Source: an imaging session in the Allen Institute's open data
# Inhibition between the pictures: upper-layer interneurons of visual cortex fill the gaps, at a level set by each picture

A mouse watches the same photograph flash on and off. Many inhibitory neurons near the surface of its primary visual cortex are held down by each flash and recover in the blank that follows. How active they are depends strongly on which photograph is being repeated. Skip one flash and these cells climb. Stop the flashes altogether and they stay high for minutes. Deeper down, another set of inhibitory cells does the more familiar job of answering each flash.

This session, from one mouse, shows the two kinds of inhibition side by side. It suggests that the much-discussed response of upper-layer interneurons to a missing stimulus is largely the first second of a return to their blank-screen state.

## The circuit and the experiment

Cortical inhibitory neurons fall into a few families, known from other work. Parvalbumin (PV) cells inhibit the cell bodies of excitatory neurons, and somatostatin (SST) cells inhibit their dendrites. Cells that make vasoactive intestinal peptide (VIP) are concentrated in upper layer 2/3. They mainly inhibit SST cells, which inhibit them in return. Layer 1 has interneurons of its own, including neurogliaform cells, which spread slow inhibition over the tips of dendrites.

In this four-month-old female, the calcium indicator jGCaMP8s was targeted to all these families together, so any family name given to a cell below is a guess. Eight planes, 400 µm wide and 40 to 314 µm deep, were imaged about 11 times a second. They held 420 inhibitory cell bodies, not counting those at the edge or probably seen twice. "Upper" means the 207 cells at 40–160 µm, in layer 1 and upper layer 2/3. "Deep" means the 175 at 248–314 µm, towards the bottom of layer 2/3. Activity is fluorescence change as a percentage of baseline (ΔF/F), and differences are given in percentage points. Fluorescence outlasts firing, which can be inferred from it only roughly.

The task was the standard one, at the stage where the eight pictures are familiar. A picture appeared for 0.25 s every 0.75 s, with grey between, and licking when it changed earned water. On 173 occasions a flash was skipped. Five minutes of grey screen preceded the hour of task. Five more followed it, and then ten repeats of a 30-second film.

The mouse ran for about 70% of the task. It caught 101 of 120 changes in the first half hour, while licking at roughly one unchanged picture in ten. Then it gave up, catching 1 of 87 in the last quarter hour. The same cells can therefore be compared in a working and an idle animal.

## 1. Seven in ten upper interneurons climb when a picture is skipped

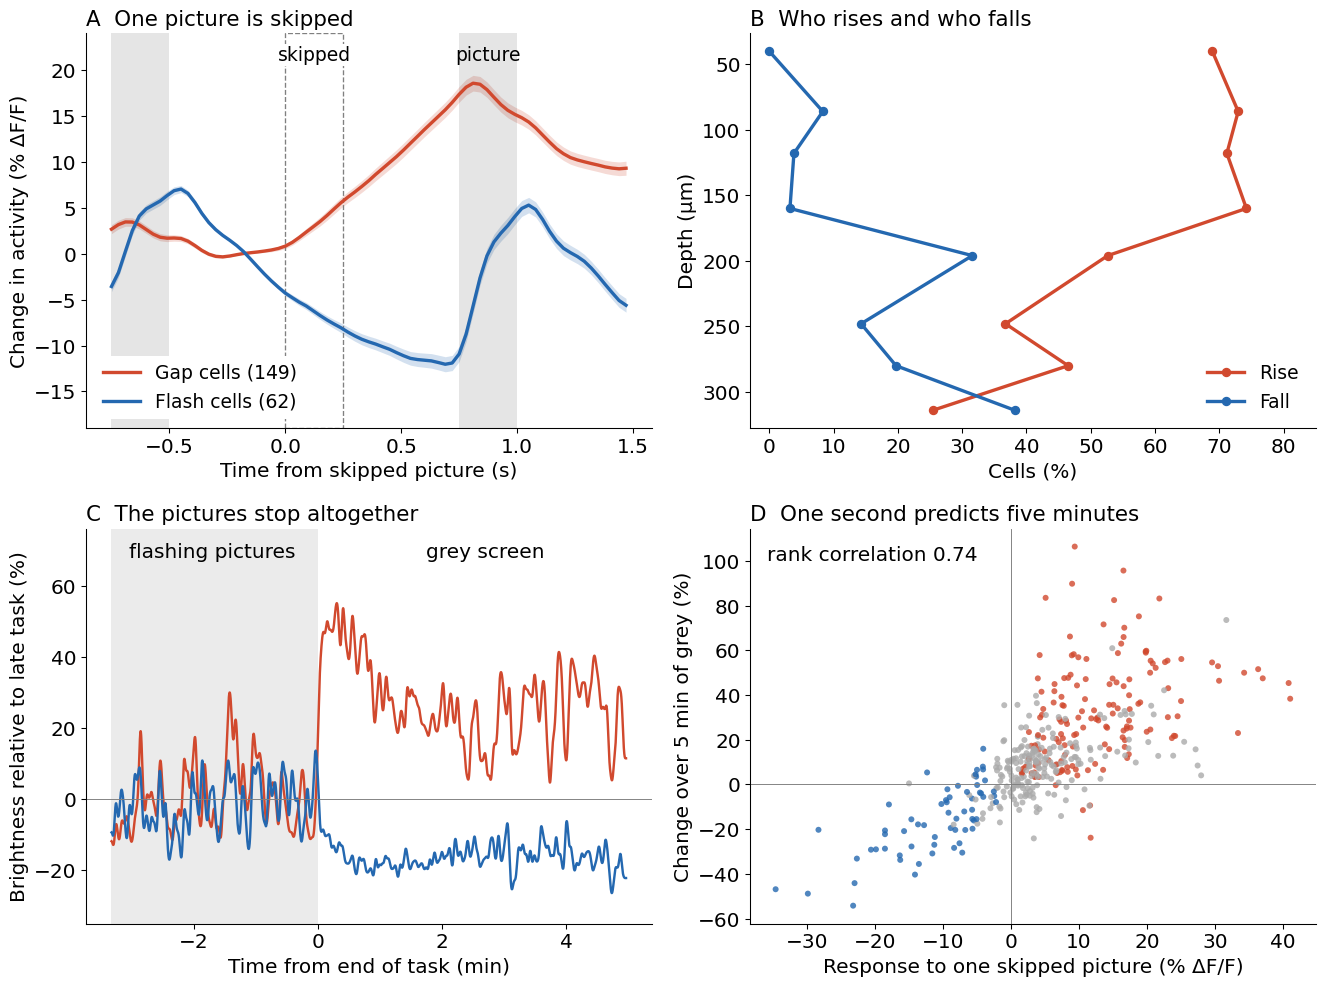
When a flash was skipped, 149 of the 207 upper cells (72%) increased their activity and only 8 decreased it. I call these 149 **gap cells**. The typical one gained 11 points by the end of the gap, against 0.3 points for an ordinary flash. As a group they rose on 91% of skips, and turned downward about 0.1 s after the next picture arrived (panel A).

The balance shifted below 160 µm (panel B). Of the deep cells, 37% rose and 24% fell, and in the deepest plane falling cells were the larger group. All 62 cells that fell, at whatever depth, were excited by ordinary flashes, typically by 6 points. I call them **flash cells**, and 54 of them lay at 196 µm or deeper. Their response nearly doubled when the picture changed, even after the mouse had stopped working. The two groups are ends of a continuum, but a cell's place along it was very stable: its responses to alternate skips correlated at 0.95 across cells.

VIP cells are known to be suppressed by familiar pictures and to ramp up during omissions in this task (eLife 2020, PMC7043888), so many gap cells are probably VIP cells. Flash cells are probably PV and SST cells driven by local excitation. The surprise is how widespread the ramp is. At 40 µm, in layer 1, where VIP cells are a minority, 31 of 45 cells rose and none fell. The ramp is therefore unlikely to belong to one family. Nor is it just stray light from the neuropil, the mesh of processes around each cell, because the cell bodies brightened more than three times as much as their surroundings.

## 2. The climb is the start of a state that lasts minutes

The end of the task amounts to a gap that never closes. Gap cells kept brightening for about four seconds, and over the first half minute they were 51% brighter than in the last five minutes of the task (panel C). They sagged during the next minute or two but were still 27% brighter in the fifth minute. Flash cells dimmed by about 16% and stayed dim.

A cell's response to one skipped flash predicted its level over these five minutes, with a rank correlation of 0.74 across all cells (panel D) and 0.70 within single planes. The mouse broke into a run just before the task ended, but running does not explain the shift. Comparing only moments of running, at 36 cm/s in both periods, gap cells were still 28% brighter on grey.

The end of the task happened only once, but its beginning gave the mirror image. Before the day's first picture, gap cells were 13% brighter than just after the flashes began, and flash cells were 18% dimmer. Again the response to a skip predicted which cells did what (0.61). Slow drift of the microscope would not produce such opposite steps.

The ramp also needed little from the animal. It averaged 14 points while the mouse worked and 12 after it quit, 15 while it ran and 11 while it stood still. Inferred firing began to rise about a quarter second after each picture vanished. In a normal cycle the next flash cut the rise short. During a skip it carried on through the moment when the picture was due and levelled off at 2.8 times its task average, close to the 2.4 times of the last four minutes of grey.

The simplest mechanism is release. Gap cells receive a steady drive, each picture knocks them down, perhaps through SST cells, and they recover when left alone. Electrode recordings in this task likewise found ramps that pass without interruption through the omitted flash (Science Advances 2025, PMC12094227). Recovery may not be the whole story, however. Gap cells overshot during the first minute after the task, which could reflect rebound from an hour of suppression, or arousal at the sudden change.

## 3. Each picture holds gap cells at its own level

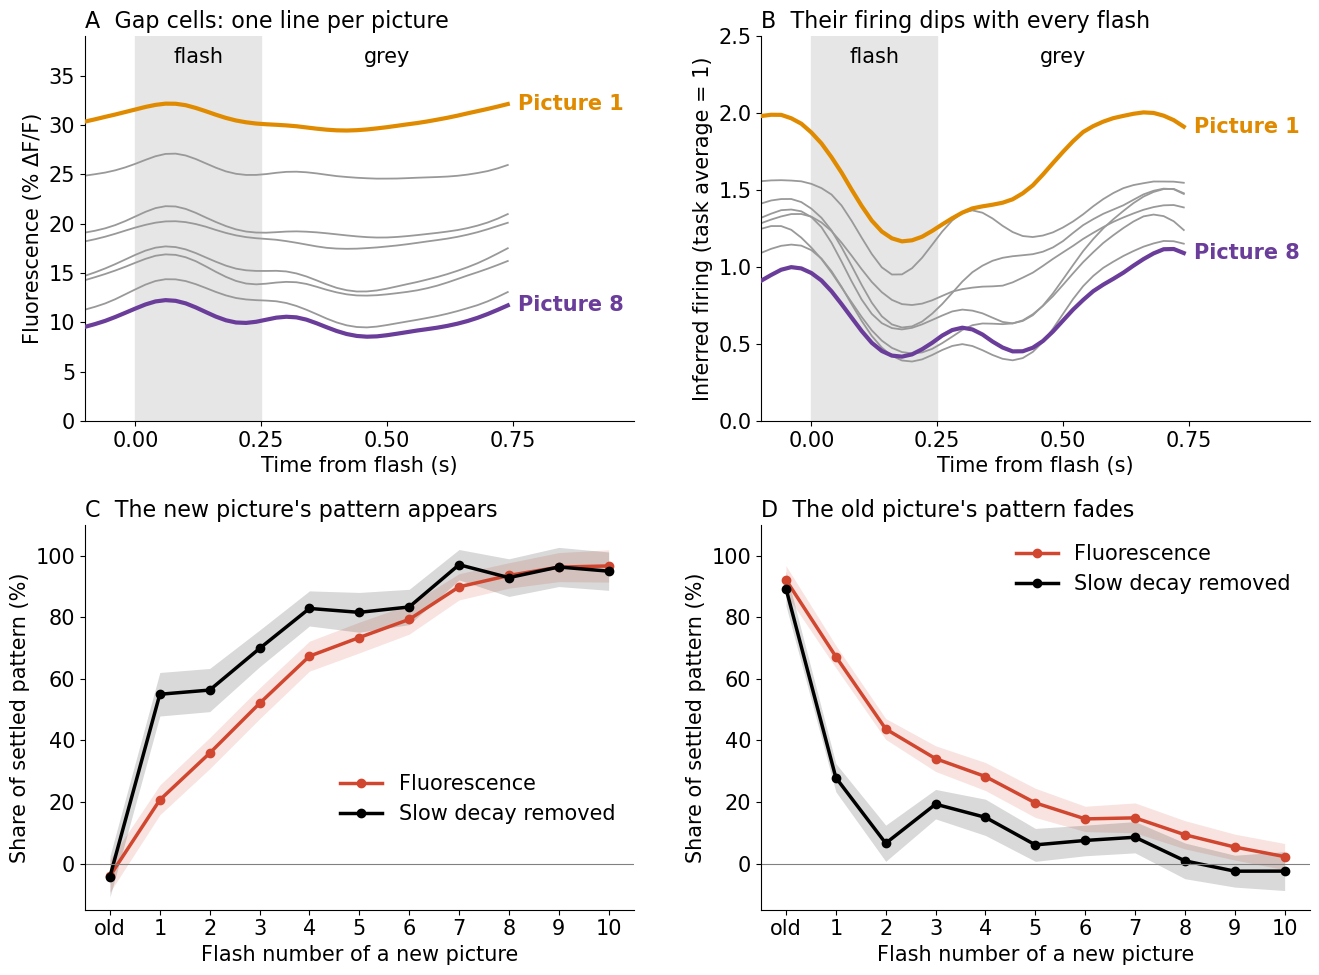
Once a picture had been repeated a few times, the average gap cell's fluorescence rippled by only 3–5 points over each flash cycle. The height of that nearly flat line depended strongly on the picture (panel A). Measured late in the grey interval, it ran from 30% ΔF/F for the most effective picture, which I call picture 1, to 9% for picture 8.

The flat line hides a rhythm. A typical gap cell's fluorescence decayed with a time constant of about 1.3 s, longer than a whole cycle. The group's inferred firing fell by about 40–65% with each flash, depending on the picture, and recovered on grey (panel B). It averaged more than twice as much with picture 1 as with picture 8.

Dependence on the picture was almost universal. The level between flashes showed it in 406 of the 420 cells (97%), allowing for running, licking, reward and time. The brief step at each flash showed it in only 57%. Fluorescence in a single grey interval identified the current picture 99.6% of the time on held-out data, against a chance rate of 12.5%. Gap cells alone gave 90%. At the end of a skip the whole population still gave 77%, but much of that is probably afterglow, since the noisier inferred firing gave only 32%.

Much of this preference was shared. Picture 1 produced the highest level in 235 of the 420 cells, including 96 of the 149 gap cells, where an even split would give each picture one cell in eight. The neuropil favoured it too, and subtracting all of that light lowers the 235 to about 180. Flash cells spread their favourites more evenly. The ranking was durable. The typical cell's preferences correlated at 0.86 between the two halves of the task, and in gap cells pictures 1 and 8 were still 23 points apart after the mouse quit.

After a change of picture, the fluorescence took time to settle. On the first flash, flash cells already showed 49% of their eventual pattern, and they reached about 90% on the fourth. Gap cells showed about 20% on the first flash and needed seven or eight flashes to pass 90% (panel C).

Much of this lag is probably calcium piling up rather than a memory held in firing. With each cell's slow decay removed, gap cells showed 55% of the new pattern on the first flash, and the old pattern dropped at once to 28% (panels C and D). The rest built up over about five seconds. That part may be real, since VIP and PV cells are known to grow more active over seconds of continued stimulation (Nature Communications 2022, PMC8873261), but only electrical recording could settle it.

VIP cells favour low contrast (eLife 2020, PMC7591255). My guess is that the level reflects how hard each picture suppresses gap cells, perhaps through its contrast in the part of the visual field that this patch serves. A weak suppressor would leave them nearer their blank-screen state. The pictures were not available to test this.

The evidence that the level matters for noticing change is weak. Pictures 1 and 2 were the two that the mouse detected least often, on 11 of 24 and 6 of 23 changes while it was working. Across all eight pictures, however, level and detection were not reliably related. The level just before a change barely predicted a hit (correlation 0.12).

## 4. Inhibitory activity drops when the mouse stops, most of all when there is something to see

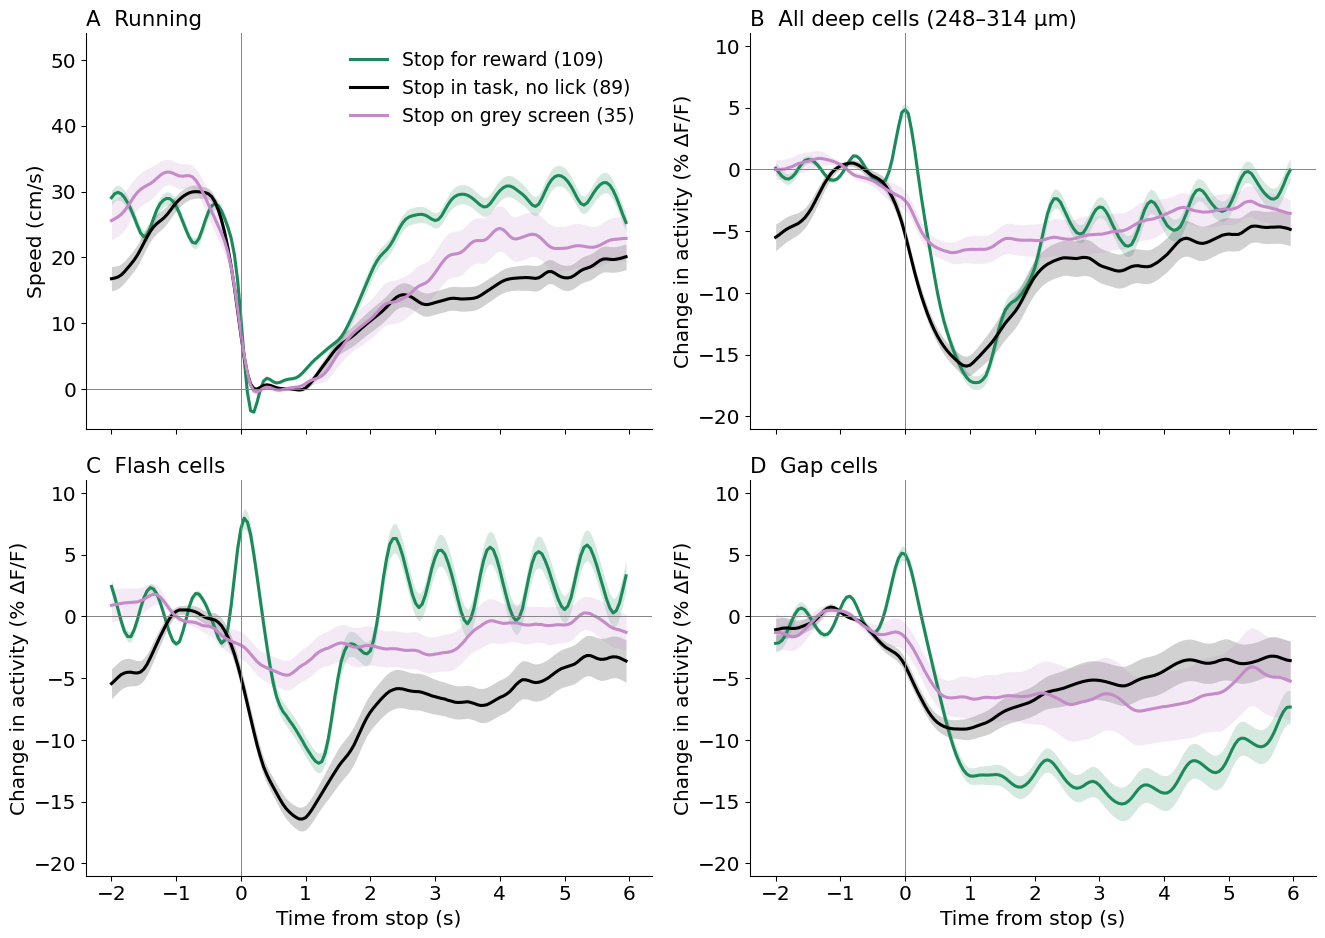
About a second after a correctly reported change, 360 cells (86%) were less active than before it, and only 11 were more active. This looks like a reward signal, but the mouse halts to drink. The population fell by 11.7 points at rewarded stops, by 11.3 at stops with unrewarded licking, and by 11.8 at stops with no lick at all. Stopping is enough to account for the early fall. The brief peak before it is a response to the new picture, which gap cells also gave when the mouse was idle.

Deep cells fell further than upper cells, 15 points against 9. Running accounted for about a fifth of the typical cell's flash-to-flash variation at 248–280 µm, against 4% in layer 1 and 8% in the deepest plane. The deep neuropil followed running more tightly still, however, and subtracting all of its light cuts that fifth to 8%. Locomotion thus acted strongly on inhibition well below most gap cells, but how much of this belongs to the cell bodies is uncertain.

The effect depended on the screen. Flash cells lost 16 points at stops without licking during the task, but only 4 at equally abrupt stops on grey (panel C). Gap cells lost 9 and 7 (panel D). Mechanical movement of the brain should not depend on what the screen shows, so it is a poor explanation for the difference.

Running probably amplifies the visual drive to flash cells, leaving little to amplify on a blank screen, while gap cells receive a more direct signal of movement or arousal. In other work, SST cells followed locomotion during visual stimulation but largely ceased to in darkness, whereas most VIP and PV cells followed it in both (eLife 2016, PMC5030095). In this respect flash cells resemble SST cells.

## 5. After a reward, gap cells stay down while the mouse runs on

Reward did leave a later mark. Between 3 and 5.5 s after a rewarded stop, the mouse was running again at 29 cm/s and flash cells had fully recovered. Gap cells remained 13 points below their earlier level, compared with 4 points after a stop without licking (panel D). After allowing for the picture, the change, running and licking, about 7 points remained tied to reward, with a wide margin (95% interval 2–15). The dip faded about seven seconds after the water.

In mice learning an auditory task, reward instead activated most VIP cells across the cortex, although more slowly in visual cortex (eLife 2022, PMC9683790). Here the picture change and the stop could have hidden a brief burst, but the lasting effect had the opposite sign. One guess is that a predictable reward carries no surprise for a practised mouse, and instead marks a few seconds in which it need not watch the screen: changes never came less than 7.5 s apart. A dip in arousal, with less acetylcholine reaching the upper layers, would fit. No pupil measurements were available to check this.

## 6. The two groups persist with nothing on the screen

On grey, with the effects of running set aside, gap cells still fluctuated together (mean pairwise correlation 0.18), and so did flash cells (0.14). Pairs drawn one from each group were almost independent (0.01).

The detailed pattern of which cell varied with which carried over from the task. Pairwise correlations on the final grey screen matched those of the task's unexplained fluctuations at 0.68, and those on the opening grey screen matched at 0.56. They were much less closely related to whether two cells preferred the same pictures (about 0.2), although eight pictures are a coarse test of taste. Spontaneous activity thus seems to reflect lasting shared inputs or connections.

The film set the two groups against each other. Averaged over repeats, their responses were anticorrelated at −0.63. Moment to moment, with running set aside, the opposition was weaker (−0.24), and on grey it vanished (−0.02). Either it needs visual drive, or a common arousal input masks it on a blank screen.

## 7. Almost no cell was indifferent, and two in layer 1 were extreme

Sixty cells showed no simple step up or down after the repeated flashes, and would ordinarily be called unresponsive. Yet most of them rippled in time with the flashes, 54 held a picture-dependent level and 43 climbed during skips. Only three cells in the whole sample ignored flashes, picture identity, changes and skips alike. All three were dim and noisy, and two of them followed the film, as did 96% of all cells. Wholly silent neurons may have escaped detection.

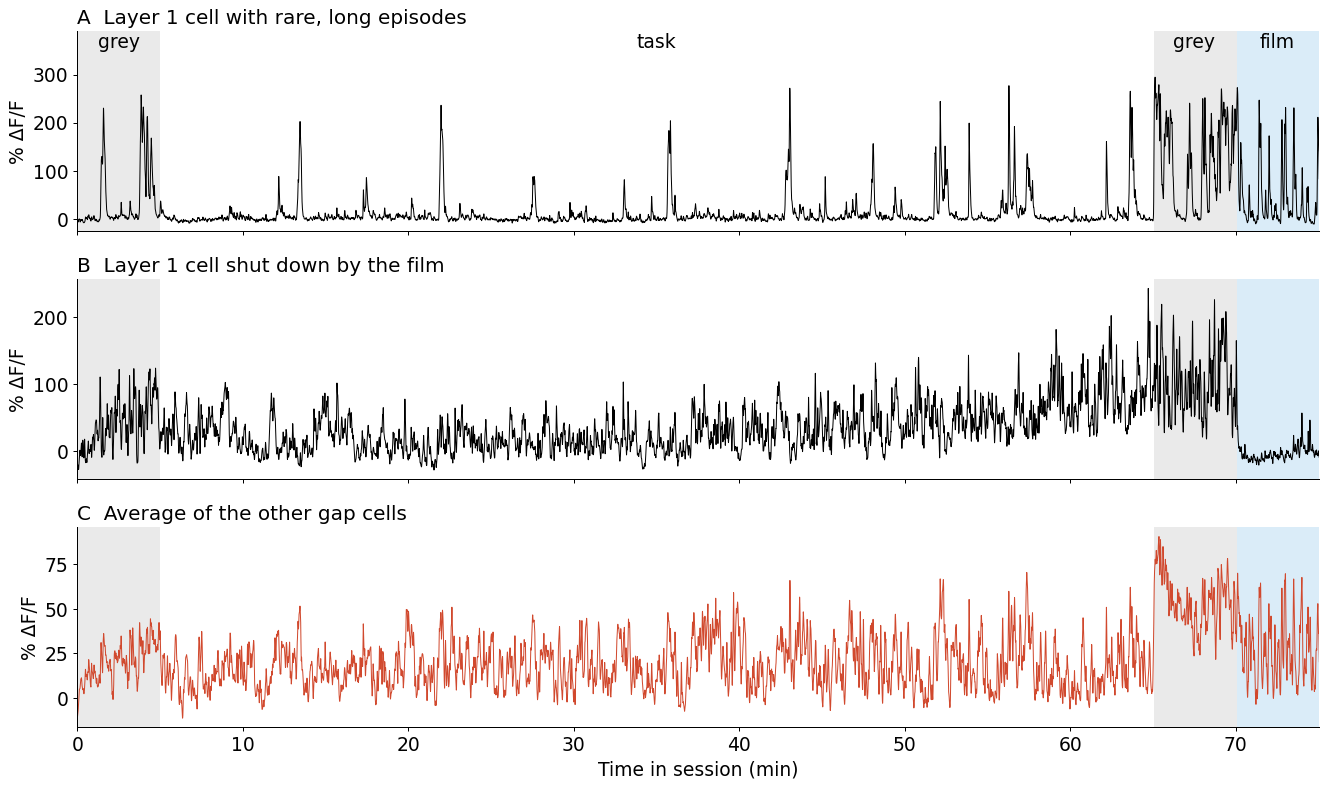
One layer 1 cell was nearly quiet for 94% of the task but erupted 16 times (panel A). Its episodes typically lasted 11 s and peaked above 200% ΔF/F. They coincided with broad surges among the other gap cells (panel C). On the final grey screen it was active 68% of the time. It behaves like a high-threshold detector of the state that its neighbours signal by degrees. Some interneurons integrate input slowly and then fire persistently (Frontiers in Cellular Neuroscience 2014, PMC3952511), which is one possible mechanism.

Another layer 1 cell was busy through both the task and the grey screens, then shut down within seconds of the film starting and stayed low for all five minutes (panel B). It was among at least eight cells less than half as bright during the film as on grey. A continuous film may leave such cells no gaps in which to recover, but the typical gap cell was no dimmer during the film than during the flashes.

## What this suggests

In this mouse, flash cells were driven by the present picture, at a strength that depended on running. Gap cells were most active on an empty screen, were held down to a different degree by each picture, and stayed low for some seconds after a reward. If they include both VIP and neurogliaform cells, their rise during a blank would relieve dendrites of one kind of inhibition while adding another. Excitatory cells were not recorded, so the net effect on the cortex remains open.

